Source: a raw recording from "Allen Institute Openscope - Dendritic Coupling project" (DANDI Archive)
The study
The authors image two depths of a visual cortical area at once in awake, head-fixed mice that are free to run on a wheel. They test whether coupling between apical dendrites and cell bodies depends on how well visual input matches predictions.

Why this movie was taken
It is one of many sessions, not chosen for what it shows. Natural movies play in their habitual forward direction. Male mouse 634402 (Cux2-CreERT2;Camk2a-tTA;Ai93, 106 days old), posteromedial visual area (PM). Layer 2/3 pyramidal neurons express GCaMP6f, brighter when calcium rises with activity. Left panel: nominal depth 52 µm, aimed at apical dendrites (may include upper somata). Right: 173 µm, aimed at cell bodies. Bright cells can ghost at the same spot in the other panel. Clip 0 to 42.56 s, 160 frames, each averaging 3 raw frames (11.2 Hz). Motion-corrected and denoised by the authors; fixed contrast set separately per panel; scale not recorded. 'Worms' 0.8–9.8, 20.8–29.8 and from 40.8 s; 'Touch of Evil' 10.8–19.8 and 30.8–39.8 s; 1 s blank screens between. Running (2.1 s means): up to 8 cm/s around 11–13 s, 7 around 19–23 s, 14 around 30–34 s; otherwise 0–2.

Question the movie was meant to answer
How does activity in each plane vary during familiar movies, blank screens and running, and how are the two planes related?

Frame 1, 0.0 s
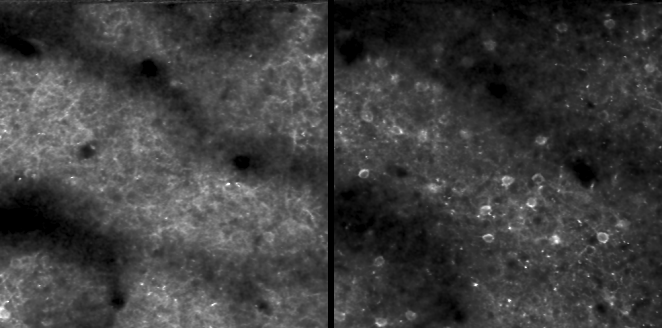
Layer 2/3 pyramidal neurons in PM are at low, scattered activity just before the first "Worms" clip, with the mouse nearly still. Each cell sends an apical dendrite up into superficial cortex, where it branches into a tuft. In other work, such tufts receive much long-range and feedback input, while basal and perisomatic synapses bring in more local and feedforward drive. Spikes open calcium channels at the soma and can back-propagate into the dendrites, and tuft inputs can evoke local calcium events, so GCaMP6f reports both compartments.

The shallow plane is a dense felt of fine processes, mostly too interwoven to assign to individual cells, with small bright points that are probably dendrites crossing the plane or active segments. The deeper plane holds scattered somata that appear as rings because GCaMP6f fills the cytoplasm and is largely excluded from the nucleus. A handful are brighter than their neighbours, but one frame cannot separate recent firing from higher expression. Blood vessels exclude the indicator and shade tissue beneath them, leaving dark bands and holes in both planes.

The experiment asks whether tufts and somata rise together or separately as familiar movies, blanks and running change their inputs.

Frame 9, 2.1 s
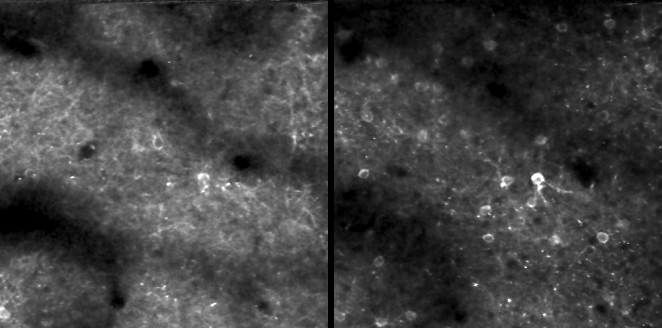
One layer 2/3 neuron in the deeper plane fires strongly about 1.3 s into "Worms". Its soma goes from a faint ring to the brightest cell between 1.9 and 2.1 s, and dendrites leaving it light up too. A rise this fast fits a burst of spikes, with calcium also entering the proximal dendrites, probably through back-propagation. Beside a neighbouring soma that barely changes, a bright spot and thin process also appear; their parent cell is unclear.

The new shallow-plane ring and spots at matching positions are probably ghosts of these deeper signals, not tuft activity. A second shallow ring has no bright deep counterpart, so it may be an upper soma becoming active.

Some signals bright at the start faded within about 1–2 s, suggesting recent firing rather than just high expression. Neither plane rose broadly at movie onset. With the mouse nearly still, this looks like sparse firing, but one event cannot establish that the film drove it.

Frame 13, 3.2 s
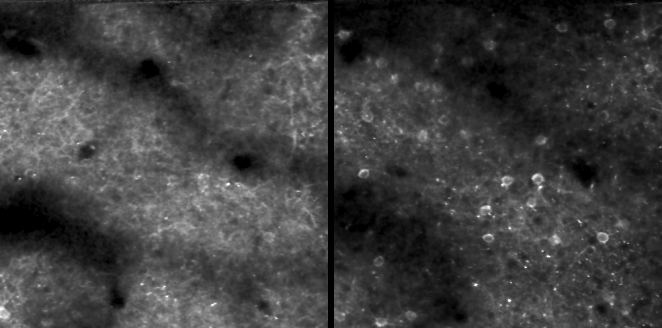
The strongly firing layer 2/3 neuron stops its burst and clears its calcium. Its soma peaks near 2.4 s, then falls back to a ring by 3.2 s. Its dendrites dim first, already weak at 2.7 s while the soma is still bright, probably because thin processes have more membrane per volume and extrude calcium faster, though they also start from a weaker signal. The apparent filling of the nucleus at the peak is probably display saturation and out-of-focus cytoplasm.

The process beside the neighbouring soma peaks and fades on nearly the same schedule, so the two cells may share input or the process may belong to the active cell. The matching shallow signal follows the deep soma, supporting a ghost.

The shallow ring without a deep counterpart also fades. A thin shallow process near the lateral edge brightens briefly around 2.4–2.7 s, possibly a dendritic event. From about 2.4 s, a deep corner soma beside a vessel becomes active and peaks near 2.7 s. The neuropil of both planes brightens slightly around 2.1–2.7 s, mostly around the active cells, then subsides. This could be input or many small processes firing with them, but most somata stay steady.

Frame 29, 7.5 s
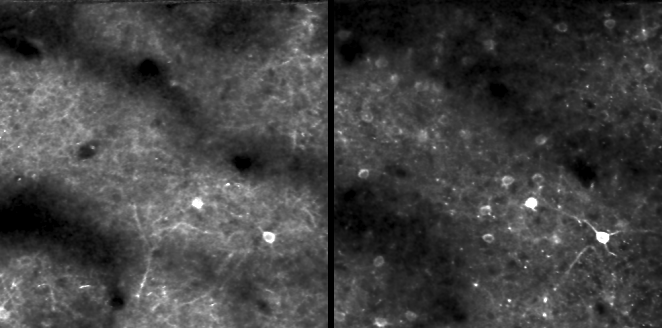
Layer 2/3 neurons in the deeper plane fire in turn, and two end up strongly active together. The corner soma beside the vessel fires harder than before, peaking near 4.6 s and fading over the next 2 s. A second cell builds up: its soma shows a small transient at about 5.1 s, probably a few spikes, and its dendrites then strengthen slowly while the soma settles, before soma and proximal branches jump between 6.7 and 7.5 s. A central soma goes from a faint ring to saturation between 7.0 and 7.5 s, which suggests a burst. Shared input could align these two, but so could chance.

The two bright shallow bodies sit exactly over these somata and are probably ghosts. The branching shallow process is different: it has no deep counterpart, so it is probably a genuine superficial dendrite. It appears faintly by 6.2 s and strengthens as the build-up cell saturates, as expected if spikes back-propagate into that cell's tuft. The connection cannot be traced, and another neuron or local dendritic input remains possible.

Several short shallow processes light up with it by 7.5 s, but most somata stay quiet, so firing remains sparse with the mouse nearly still.

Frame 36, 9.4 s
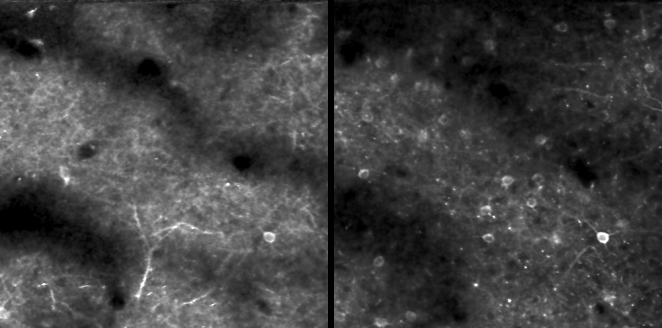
The two co-active layer 2/3 neurons now separate. The central cell stops firing almost at once and returns to a ring by about 8.0 s, whereas the build-up cell probably keeps spiking: its dendrites stay bright until about 8.3 s and drop by 8.6 s, but its soma stays saturated until about 8.8 s and regains a ring only by 9.4 s. Its dendrites again dim before the soma, and both shallow bodies follow their deep somata, as ghosts should.

The branching superficial dendrite behaves differently, brightening further to a peak near 9.1 s while the build-up cell's dendrites fade. This weakens my earlier suggestion that it is that cell's tuft driven by back-propagation. It more likely belongs to another neuron, perhaps one with its soma outside the imaged planes, or carries locally generated calcium.

From about 8.8 s, a compact superficial body beside a vessel also rises without a bright deep counterpart, so it is probably an upper layer 2/3 soma starting to fire. Another superficial structure near a vessel and some thin deep processes brighten too. Activity thus shifts between cells while the same movie continues, and most somata stay steady.

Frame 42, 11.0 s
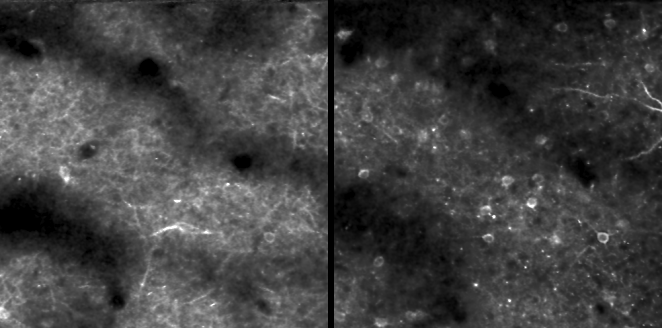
One superficial neuron fires through the blank screen while the earlier activity fades, and then a few cells switch on together as "Touch of Evil" begins. The compact body beside the vessel, probably an upper layer 2/3 soma, peaks near 9.6 s and stays bright to 11.0 s without a deep match. A small deep spot is bright from about 10.2 s. The build-up cell has stopped its burst: its soma falls steadily, its ghost with it, and the branching superficial dendrite fades from about 9.6 s.

Between 10.7 and 11.0 s, several deep dendrites converging on the lateral edge brighten abruptly, probably from a burst in a neuron just outside the field. The central soma that fired at 7.5 s also rises sharply, and the corner soma returns at 10.7 s and strengthens.

In the same step, the arched side branch of the superficial dendrite flares while its presumed trunk keeps dimming. With no deep counterpart, this could be a local dendritic event confined to one branch. Equally, the flare may belong to a second neuron's dendrite lying alongside, so my single-tree reading is uncertain.

Movie onset could drive these responses, but running and its arousal begin around now too, and most neighbours stay quiet.

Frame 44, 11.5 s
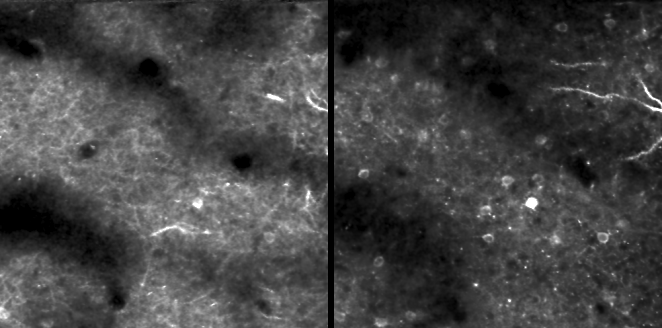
The central layer 2/3 neuron keeps firing as "Touch of Evil" starts and running picks up. Its deep soma goes from a bright ring at 11.2 s to saturated at 11.5 s, probably a burst, and the shallow body over it is probably its ghost. The deep dendrites converging on the lateral edge also brighten along their lengths, which strengthens the case for a parent neuron firing outside the field. The curved shallow process there overlies their brightest stretch and may be a ghost too.

A short, thick shallow segment and a process below the vessel brighten without clear matches in the deep plane, so they are better candidates for real superficial dendritic activity. The side branch peaks near 11.2 s, then weakens.

The superficial body beside the vessel and the deep corner soma lose most of their signal within about 0.5 s. Fine structure and neighbouring somata around them hold steady, so this is probably fast calcium clearance once firing stops, not a shift in depth with running. Most other somata stay steady, and the neuropil brightens only slightly in both planes.

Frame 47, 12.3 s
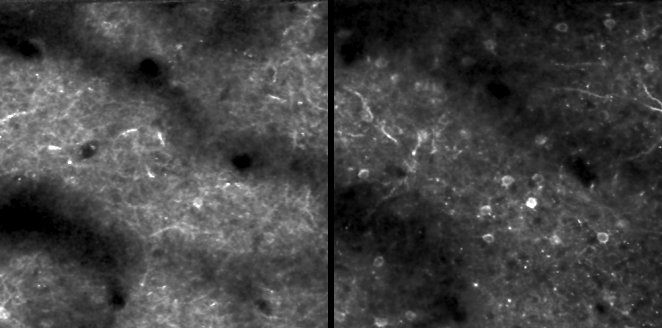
A new group of dendrites switches on across both planes on the medial side, while the earlier activity subsides. Deep processes and several shallow segments around a small vessel are faint at 12.0 s and bright by 12.3 s. Most shallow segments do not lie over the deep ones, so ghosting cannot easily explain them. No soma saturates, but one brightly beaded deep process runs into a hazy, filled-looking soma that brightens modestly with it, making that cell a candidate parent slightly out of focus. Another deep process passes an existing ring and leaves that cell almost unchanged. One neuron near the deeper plane could have fired, lighting basal dendrites below and its tuft above, probably by back-propagation. Several neurons sharing input remain possible.

The lateral dendrites hold until 11.8 s and then fade by 12.3 s, as do the curved shallow process and short thick segment. The shared timing means that segment could belong to the same cell. The central soma stays saturated to 12.0 s and is only starting to clear, probably after sustained spiking.

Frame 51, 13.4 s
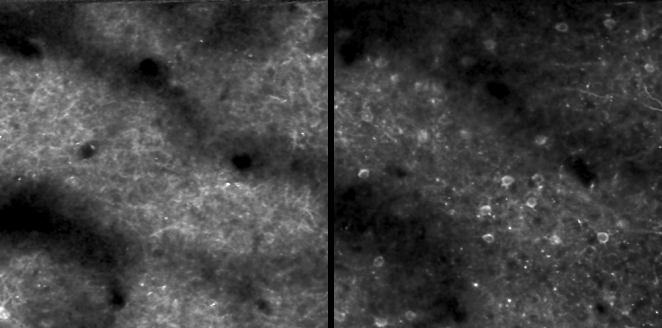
The medial dendrites clear their calcium in both planes after one brief event. The shallow segments are much weaker by 12.6 s and nearly gone by 12.8 s, while the deep processes fade over the same period and leave only traces at 13.1–13.4 s. This smooth decline beside steady somata fits extrusion after a short burst. The shared timing suits one neuron spanning both planes, but co-active cells remain possible. The hazy deep soma joined to the beaded process dims with it, and a diffuse patch at that process's other end peaks slightly later, near 12.6 s.

The central soma ends its sustained firing, returning to a ring by 12.8 s as its shallow ghost fades. The lateral dendrites also keep dimming.

One small deep spot flares at 12.8 s and decays by 13.4 s with almost no shallow match, probably a dendrite crossing the plane. Otherwise the population quietens while the film continues. Running also drops, to about 1 cm/s from roughly 12.8 s, so the film alone sustains no broad activity here and falling arousal could contribute.

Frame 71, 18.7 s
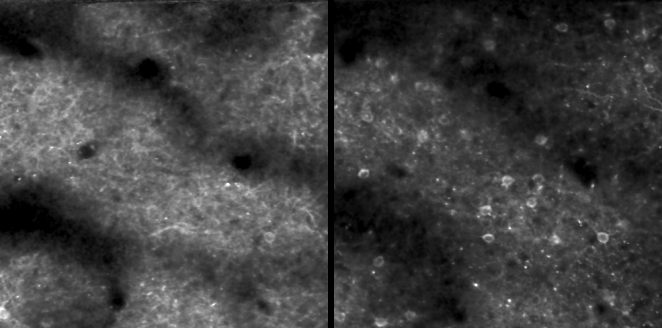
Two familiar layer 2/3 neurons in the deeper plane fire one after the other as "Touch of Evil" continues and the mouse is nearly still. After about 2.5 s of quiet, the central soma is barely raised at 16.1 s, saturates by 16.9 s and is back to a ring by 17.9 s. The build-up cell, which fired late in "Worms", is unchanged at 16.9 s, saturates at 17.4 s and is near baseline by 18.7 s. These are probably brief spike bursts with calcium cleared within a second or so. The same pair was active at 7.5 s, so they may share some input, and neither is exclusive to one film. The shallow bodies over both somata are probably ghosts.

A small superficial body without a deep match brightens from about 14.5 s and stays bright to about 17.9 s, spanning both bursts, so it is probably firing or a dendritic event in another cell.

The arched superficial branch that flared at 11.0 s also brightens slowly from about 17 s, and lateral deep dendrites are faintly visible by 18.7 s. No newly active soma accompanies them, and both begin before running resumes, so slow dendritic calcium is the likelier reading.

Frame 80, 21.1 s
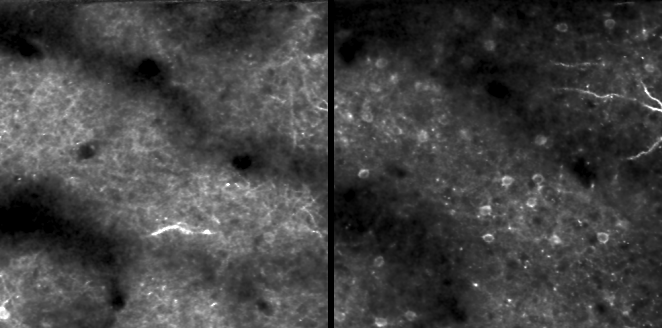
Two layer 2/3 neurons fire briefly during the blank screen, and then dendrites in both planes light up as "Worms" begins. A small medial body in the deeper plane and the neuron that burst at 2.1 s both rise at about 20.1 s. The latter's response is weaker than its first burst and it is back to a ring by 20.9 s, showing that it can fire with no film playing. The medial body is well down by 21.1 s, and the shallow spot matching it is probably a ghost. Running had resumed by then.

The lateral deep dendrites are already rising at 20.3 s, before film onset, and then jump between 20.9 and 21.1 s. Their repeat activation again suggests a neuron bursting just outside the field. Film onset may have boosted it, but cannot have started it.

The arched superficial branch surges in the same step without a deep match, as it did at the previous film onset, while its presumed trunk stays dim. It is probably a real dendrite that can act apart from that trunk, and it perhaps shares input with the lateral neuron. Stable surroundings favour calcium over movement.

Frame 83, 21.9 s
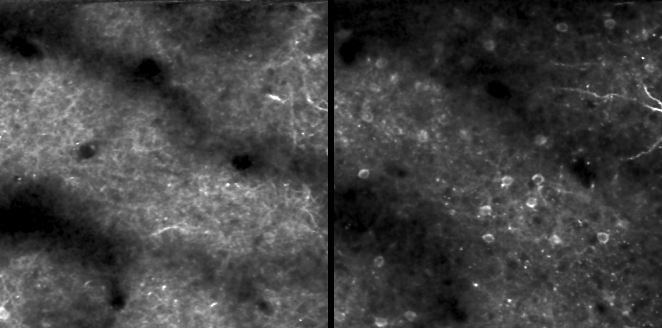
Dendritic activity hands over within the superficial plane about a second into "Worms", while running continues. The long superficial process holds to 21.4 s and then fades to a faint line by 21.9 s, as expected when calcium is extruded after one brief event.

As it fades, a short thick segment toward the lateral edge, faint at 21.1 s, rises to a peak at 21.7 s without a clear deep match. It is probably the one that accompanied the lateral dendrites at 11.5 s. Repeated pairing would strengthen the case that they share a cell or input, with the segment lagging. The nearby curved process also peaks at 21.7 s, when the finer deep dendrites are already dimming. That lag makes a pure ghost less likely, though saturation of the deep stretch beneath it hides its true time course.

Two neighbouring deep somata rise modestly, probably from a few spikes. Most others stay steady, so activity remains sparse.

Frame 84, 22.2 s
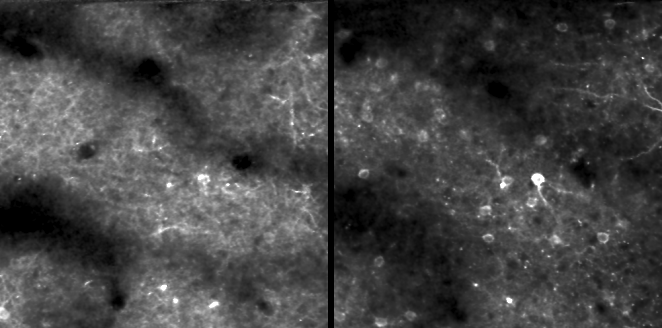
The layer 2/3 neuron that burst about 1.3 s into the first "Worms" clip fires strongly again at nearly the same film moment, about 1.4 s in. Its deep soma jumps from a ring to saturation within 0.3 s and its proximal dendrites brighten, probably through back-propagating spikes. The spot and thin process beside its barely changed neighbour return too, so that pairing is reproducible, through either shared input or one cell's dendrite. The mouse was nearly still before and is running now, which favours film content over arousal as the driver. Its weaker response in the blank at 20.1 s shows the film is not its only drive.

The shallow ring and spot over these signals are probably ghosts. The shallow ring without a deep counterpart that appeared at 2.1 s returns as well, with neighbouring branches and spots, so a small set of superficial structures repeats with this cell. They may be real dendrites or an upper soma, perhaps including this cell's tuft.

Meanwhile the lateral deep dendrites, short thick segment and curved process all fade as calcium clears. Most other somata stay quiet.

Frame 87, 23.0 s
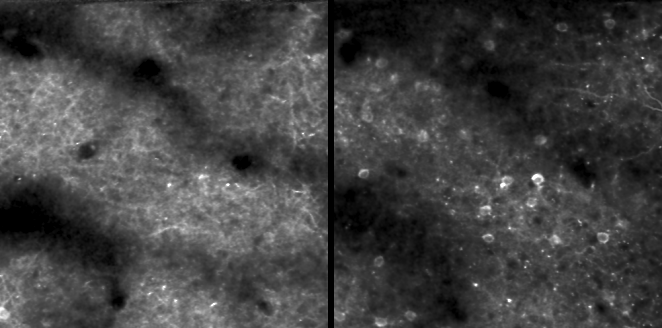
The repeat-firing layer 2/3 neuron ends its burst and clears its calcium, much as it did in the first "Worms" pass. Its soma peaks near 22.5 s, about 1.7 s into the clip, while its dendrites are already starting to dim, and it regains a ring by 23.0 s. The earlier peak came about 1.6 s in, so the match now covers the peak and decay as well as the onset, which modestly strengthens a film-locked response. The thin process beside the neighbour fades with this cell's dendrites, although its bright spot lingers.

In the superficial plane, the small branch cluster and isolated spots are still visible at 22.5 s and much weaker by 22.8 s, in step with the deep dendrites and ahead of the soma. That would suit this cell's tuft, but co-active cells would look the same. One of those spots overlies a fading deep spot, so it may be a ghost. Most other somata hold steady, though one ring on the medial side of the deeper plane fades, leaving the population quiet despite running.

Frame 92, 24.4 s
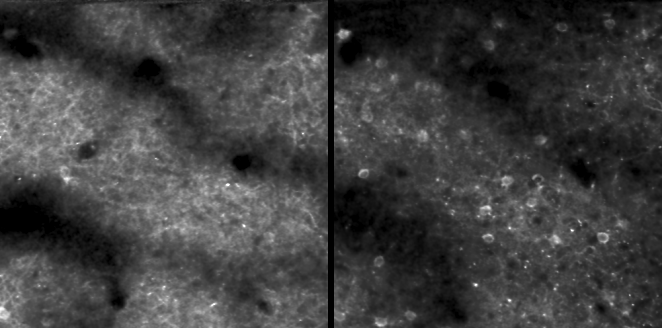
Calcium clearance finishes in the repeat-firing neuron while activity moves to different cells, about 3 s into "Worms" and as running stops at roughly 23.4 s. Its soma returns to a faint ring by 23.6 s, and the lingering spot beside its neighbour fades by about 23.8 s, later than the cell's own dendrites. The lateral deep dendrites and the arched superficial branch also keep dimming.

In the superficial plane, the body beside the vessel that was active around 9–11 s rises again at 23.6 s, peaks around 23.8 s and is weaker by 24.4 s. With no bright deep counterpart, it is probably an upper layer 2/3 soma firing a short burst. The deep corner soma rises almost together with it but stays bright, suggesting longer firing. It was also active about 3.5–4 s into the first "Worms" pass, so this may be a film-timed response, here with the mouse coming to rest. Another deep soma on the same edge brightens briefly near 24.1 s.

A deep spot and a slightly offset shallow spot appear together at 24.1 s, possibly one oblique dendrite crossing both planes, as a ghost should align exactly. Most other somata remain steady.

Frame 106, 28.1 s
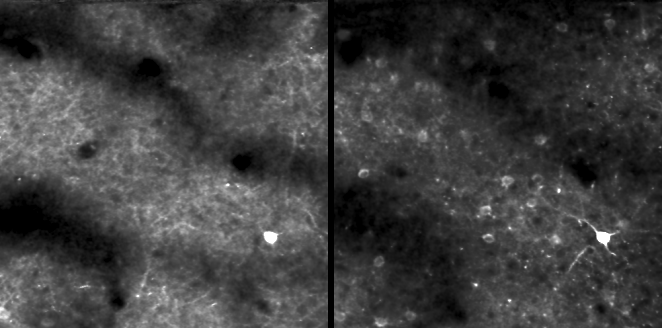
The build-up neuron appears to repeat its response at nearly the same moment of "Worms". Its dendrites strengthen slowly from about 25.5 s and are clear by 26.8 s while its soma stays a ring, with no soma transient like the one at 5.1 s. This could reflect spikes too few to show in the soma, or dendritic input. The soma and proximal branches then jump from 27.0 s and saturate by about 27.3–27.6 s, 6.5–6.8 s into the clip, against about 6.7 s before. The mouse is nearly still in both passes, so film content is a plausible driver, but the same cell also fired 6.6 s into "Touch of Evil", so it is not tied to one film. The central cell that fired beside it last time does not join now, so that pairing was probably chance or unreliable shared input.

The branching superficial dendrite returns too, faint by 26.8 s and still strengthening at 28.1 s. Recurrence revives a link with this neuron, but the dendrite lies well to its side, so a separate cell preferring the same film segment fits as well.

The deep corner soma stops firing and fades from about 26 s. Most neighbours remain quiet.

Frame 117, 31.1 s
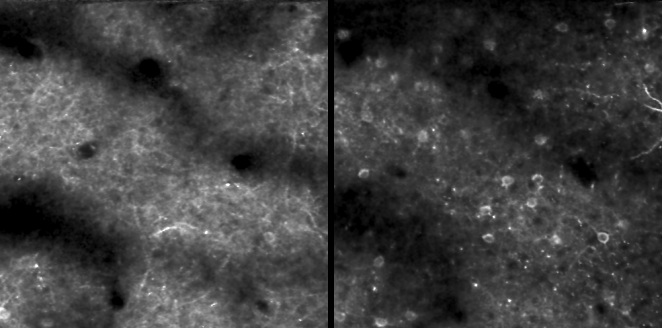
The build-up neuron ends its burst on much the same schedule as in the first "Worms" pass: its soma is still saturated at 28.6 s, clearing by 29.2 s and a ring again by 29.4–29.7 s, with its shallow ghost fading in step. The branching superficial dendrite again peaks later, around 28.9–29.4 s, as this cell's dendrites fade. That repeated lag weakens the link I revived and favours a separate neuron or local input tied to the film's end.

The superficial body beside the vessel also returns as the film ends, more weakly than before, and peaks near 30.5 s in the blank. A deep spot that was bright in the first blank is bright again. The blank after "Worms" thus has its own repeating activity, perhaps a response to the film's end or to its screen going blank.

"Touch of Evil" onset brings back another earlier pattern. By 31.1 s the lateral deep dendrites are bright, probably from the same neuron outside the field. The arched superficial branch dims by 30.5 s, then flares again while the trunk stays weak, supporting an independent branch event or a second dendrite. Running begins near both "Touch of Evil" onsets, so film and arousal remain confounded. One central deep ring also brightens modestly.

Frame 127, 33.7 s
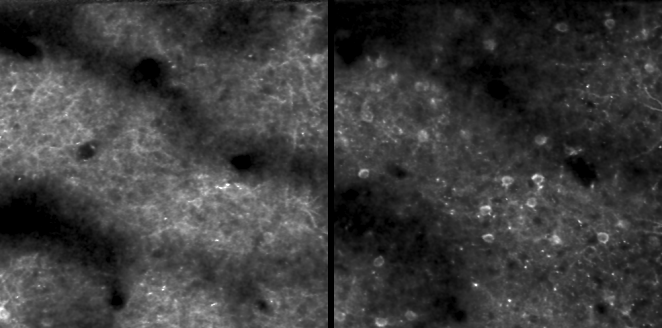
Layer 2/3 neurons replay nearly the whole opening sequence of the first "Touch of Evil" pass. The central soma saturates by 31.6 s and is a ring again by 32.9 s (2.1 s into the clip, versus 2.0 s before), with its ghost following. The lateral dendrites and short thick superficial segment peak up to about 31.9 s, more weakly than before, and drop by 32.4 s, which strengthens their pairing. The medial dendrites then flash in both planes at 32.4 s and are nearly gone by 32.9 s, when the same small deep spot flares that did so about 2 s into the first pass.

Such ordered timing suggests cells tuned to successive film moments. Running accompanies both passes, but the medial dendrites stayed quiet when running met "Worms" onset. The deep spot now has a faint shallow match, probably a ghost.

A deep process beside the vessel peaks near 33.2 s. A separate superficial process beside the vessel brightens only from 33.5 s, just before a central soma rises modestly at 33.7 s. The corner soma again loses its signal within 0.5 s. Its surroundings stay steady, so brief firing at film onset fits better than a shift in depth.

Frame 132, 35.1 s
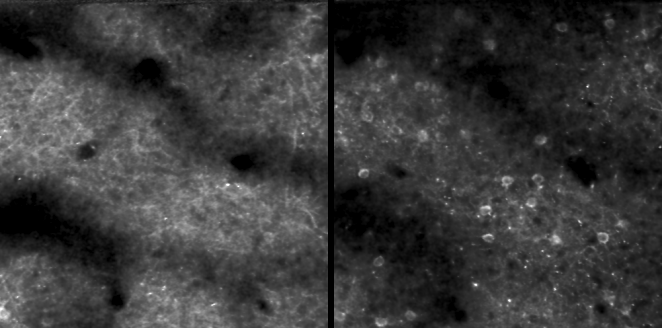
The repeat-firing "Worms" neuron turns its modest rise into a short burst during "Touch of Evil", then clears its calcium. Its soma peaks at 34.0 s, is already dimmer at 34.3 s, and is an ordinary ring by 34.5 s, fading further by 35.1 s. A decay this quick fits a few spikes rather than sustained firing. The small shallow signal directly over it is probably a ghost. I noted no matching burst about 3.2 s into the first "Touch of Evil" pass, so not every response repeats with the film.

The nearby superficial process beside the vessel has no deep match. It peaks near 33.7 s and fades by 34.3 s, about one frame ahead of the soma. This overlap is too close to exclude that cell's own dendrite, though local input or another neuron remains possible.

As running falls from its fastest bout to rest, the neuropil of both planes dims together by a few percent from about 33 to 35 s. Less shared input could explain this, but so could blood absorbing more light: in V1, activity-independent GFP also changes with running and visual stimulation as vessels change size [PMC12119086]. The lateral dendrites lose their remaining signal while most somata hold steady.

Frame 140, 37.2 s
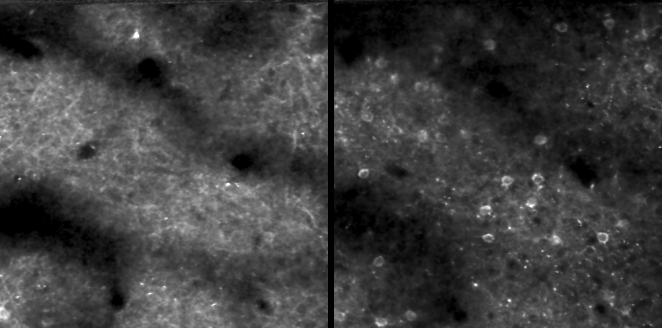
One superficial structure switches on sharply about 6 s into "Touch of Evil", while the deeper neurons stay mostly quiet and the mouse is nearly still. A small compact body with a short pointed process is absent from the shallow plane at 36.4 s, bright by 36.9 s and stronger at 37.2 s. It is the superficial body that was bright through this film moment in the first pass, though then it rose gradually from about 3.7 s in. Its recurrence suggests a preference for this part of the film. The matching deep position has no bright soma, so this is unlikely to be a ghost. It is probably an upper layer 2/3 soma caught at its edge, or a thick apical dendrite of a cell lying between the planes, filling with calcium during a burst. A purely local dendritic event is also possible.

The neuropil of both planes recovers from its dip in the same step, so shared input or a change in blood absorption accompanies this event.

Two central deep somata, the repeat-firing cell and the one that fired at 16.9 s, rise modestly by 37.2 s, probably from a few spikes. Neither they nor the build-up cell saturates, so the deep bursts of the first pass are not reliably film-locked.

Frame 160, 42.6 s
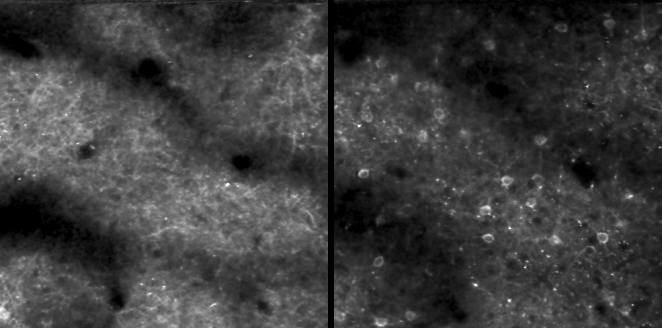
The superficial body ends its burst during the last seconds of "Touch of Evil", and then the arched superficial branch flares as "Worms" returns with the mouse nearly still. The body's calcium is well down by 38.0 s and gone by 39.1 s, as after a short spike burst. One raised central deep soma also fades to a dim ring. A superficial spot on the medial side brightens around 38.8–39.3 s, probably a local dendritic event.

The arched branch is faint through the blank, brightens at 41.0 s, peaks at 41.2 s and is nearly gone by 41.8 s, with its presumed trunk and the deep plane beneath it quiet. It has now flared within about 0.5 s of four film onsets, for both films, and this time without running. An onset response, such as to the screen changing, is therefore likelier than arousal alone. The lateral deep dendrites, active at the three onsets that came with running, stay flat here, so the arch can act without them, and running may matter for their response.

At 42.6 s one medial deep ring and a short lateral dendrite are newly bright, probably from modest firing. The repeat-firing neuron stays at baseline past its earlier peak moment, so its preference is unreliable.

